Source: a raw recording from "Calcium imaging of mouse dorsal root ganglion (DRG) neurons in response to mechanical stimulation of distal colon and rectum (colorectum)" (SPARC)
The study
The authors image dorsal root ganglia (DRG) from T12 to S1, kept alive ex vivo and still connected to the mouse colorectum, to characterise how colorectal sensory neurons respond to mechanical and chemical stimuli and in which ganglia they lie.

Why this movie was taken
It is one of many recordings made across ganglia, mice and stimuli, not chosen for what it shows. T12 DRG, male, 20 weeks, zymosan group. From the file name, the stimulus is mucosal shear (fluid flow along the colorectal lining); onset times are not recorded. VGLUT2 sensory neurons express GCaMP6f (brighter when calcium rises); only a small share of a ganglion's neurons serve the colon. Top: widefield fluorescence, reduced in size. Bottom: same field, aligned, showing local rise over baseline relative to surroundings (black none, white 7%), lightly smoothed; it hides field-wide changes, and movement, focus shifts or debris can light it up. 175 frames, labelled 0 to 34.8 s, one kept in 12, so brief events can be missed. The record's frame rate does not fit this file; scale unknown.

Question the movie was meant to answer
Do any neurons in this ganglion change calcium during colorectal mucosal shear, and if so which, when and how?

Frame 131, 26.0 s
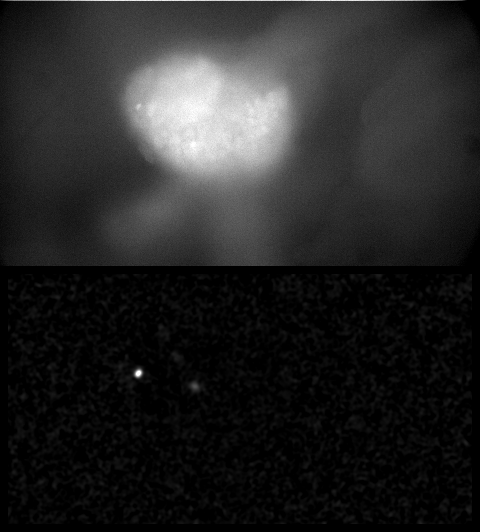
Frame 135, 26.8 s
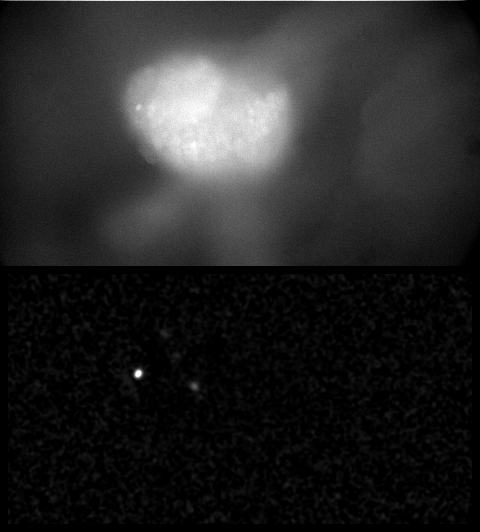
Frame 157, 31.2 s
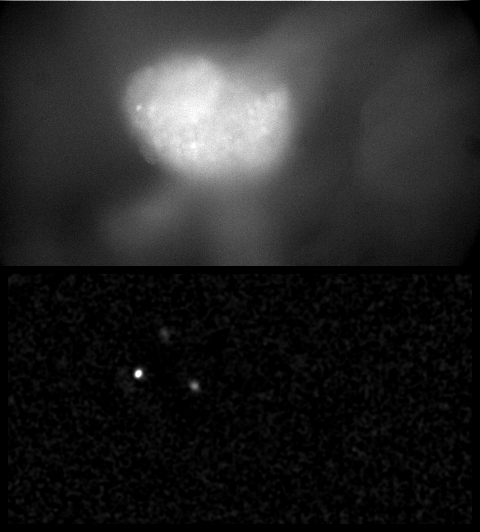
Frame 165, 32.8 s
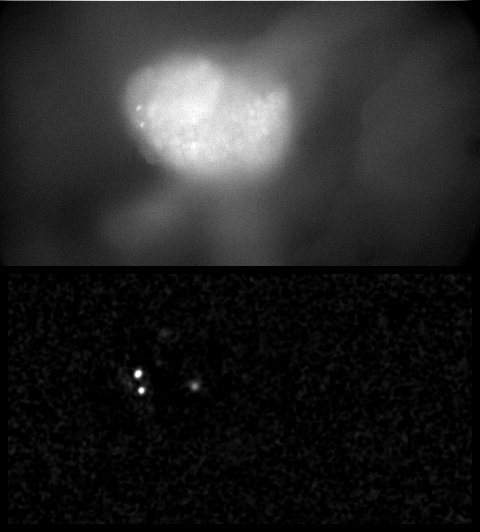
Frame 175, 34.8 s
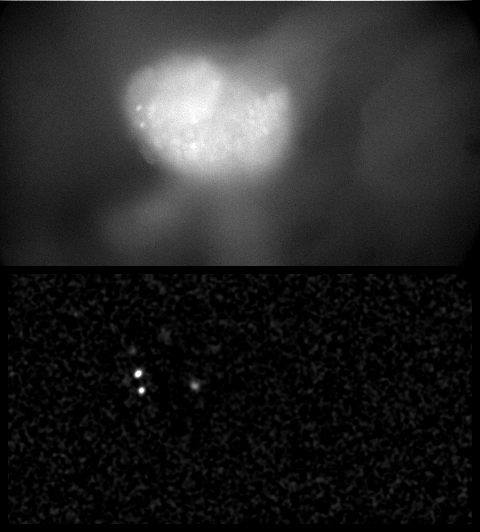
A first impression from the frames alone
A close neighbour switches on about 6.5 s after the first marginal neuron. Seen: a second compact soma right beside the first appears from about 31.4 s and is near display maximum by 32.6 s, while the first stays fixed and bright. These are the two strongest events in the movie, and they occur at nearly touching sites in a ganglion with many visible somata. Established: DRG neurons can excite neighbours through satellite glia and diffusible ATP, and coupling is reported to rise in inflammation. Inference: a delay of seconds is too long for electrical coupling alone but could suit build-up of potassium, ATP or a glial signal around a tonically firing cell. Chance, shared innervation or local damage at the edge also fit.

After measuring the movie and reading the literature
Second edge neuron lights up seconds later
In one recording of a mouse sensory ganglion two small nerve cells, close but not touching, lit up 6.6 seconds apart; in 1 other recording the second was active while the first stayed silent, so it can be active without the first, though whether the first influenced it here is untested.

What cannot be tested comes first. Shear onset was not recorded and no blocker or single-cell stimulation was used, so no cause can be shown. There is one A-then-B sequence, in one movie.

Near the left edge of this T12 ganglion two small neurons brighten late. Cell A is quiet for about 25 s apart from a flicker at frame 118, then jumps from frame 128 and stays up. Cell B climbs from about frame 160. Their half-rises are 6.6 s apart. Both are plain in raw single frames, about 26% and 18% over local intensity, with steady position and sharpness and no saturation. Display processing did not create the events, although it did create the look of near-contact: the centres are about four cell-diameters apart, and the midpoint stays dark.

The strongest evidence on dependence is the companion distension recording of the same plane. A spot within a pixel of B is already active at the first frame, fluctuates and returns to baseline by about frame 60, while A stays flat. So in 1 of 1 usable recordings B was active without A. This narrows the claim to 'B can be active alone'; it does not show that A had no effect in the main movie. In 2 other movies both sites are silent, but in a different focal plane.

Several measurements lean the other way. Only 4.8% of random positions lie this close to A, and three random cells contain such a pair 14% of the time. A first pooled test found an excess of close pairs (5 of 30, P 0.019), but it counted two cells twice. Corrected, it gives 2 of 21 against 0.9 expected (P 0.23), or 3 of 33 against 1.4 (P 0.16) with a looser list: above expectation, within chance, and too small to exclude a real effect. Another close pair, with onsets about 7 s apart, occurs in the distension movie, though blur from the broader cell complicates it.

I read this as two separately driven sensory neurons, B being prone to ongoing activity. Whether each follows its own ending or a shared, slowly arriving stimulus cannot be decided. Weak cell C, more than 50 pixels away, began before A, so staggered onsets are not limited to neighbours. Damage remains open for A, whose plateau outlasts the file.

The source text read reports no pair timing. The nearest paper opened on mechanism reviews increased glial and neuronal coupling after colonic inflammation. What is new is a single unreplicated sequence, which gives that mechanism no specific support.

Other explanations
Probabilities are exclusive of each other and of the 80% above.
1. Slow A-to-B influence by glia, ATP or potassium (about 8%). For: close pair, right order, zymosan mouse, close-pair counts slightly above expectation, one other close staggered pair; a glial wave would not show with this neuronal sensor (inference). Against: B active without A in 1 of 1 same-plane recording; not touching; pair counts within chance.
2. Local damage or deterioration at the margin (about 10%). For: sustained plateaus, edge position, both cells still up at the end. Against: B returned to baseline in Lyr2_2 and fluctuates here. Nothing tests this for A, which was seen active in only 1 of 4 movies.
3. Movement, focus or debris (about 2%). Against: steady registration and sharpness, stationary cell-sized spots in raw frames, B seen at the same site in 2 of 2 same-plane files.
Identity caveat: in widefield, the Lyr2_2 spot could be another cell overlying B; the 1 px match and similar width make this unlikely, not impossible.

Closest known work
Nearest opened on the proposed mechanism: PMC4602093 (passages), a review: colonic inflammation (DNBS) raises glial dye coupling and neuron-neuron coupling (12.1% versus 0.7%) in S1 ganglia. Same: inflamed colon, sensory ganglion, coupling. Differs: dye and electrical recording, no lag between two imaged cells. Left as new: one unreplicated sequence, which does not test coupling.
Nearest opened on the method: PMC7991386, same preparation, single-neuron responses; no pair analysis in the text read. PMC6513768 (passages): 791 lumbosacral colorectal neurons, only high-threshold muscular somata clustered; no lags in passages read.
PMC9330736 (passages): glial P2X7 agonist raises DRG neuron excitability; no pair lags in passages read.
Kim et al. 2016, 'Coupled activation of primary sensory neurons contributes to chronic pain': title seen in a reference list, not found by search, not opened.
PMC9916822: search abstract only, not opened.

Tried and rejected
- First pooled pair test (5 of 30, P 0.019): rejected because A and one Lyr2_2 cell were each counted as two peaks; redone in a check.
- The looser all-peaks list gave P 0.052 in the main movie and 0.025 in Lyr1_2; it includes the same double counts, ring artefacts and noise peaks, so it is not used, but it is reported.
- Whole-field peak-finding gave hundreds of noise peaks in companion movies.
- Travelling signal between A and B: no rise at the midpoint; a small rise beside A is its own blur.
- Lyr1 movies as confirmation: A and B are flat there in a different focal plane.
- Lag statistics: too few clear onsets to test.

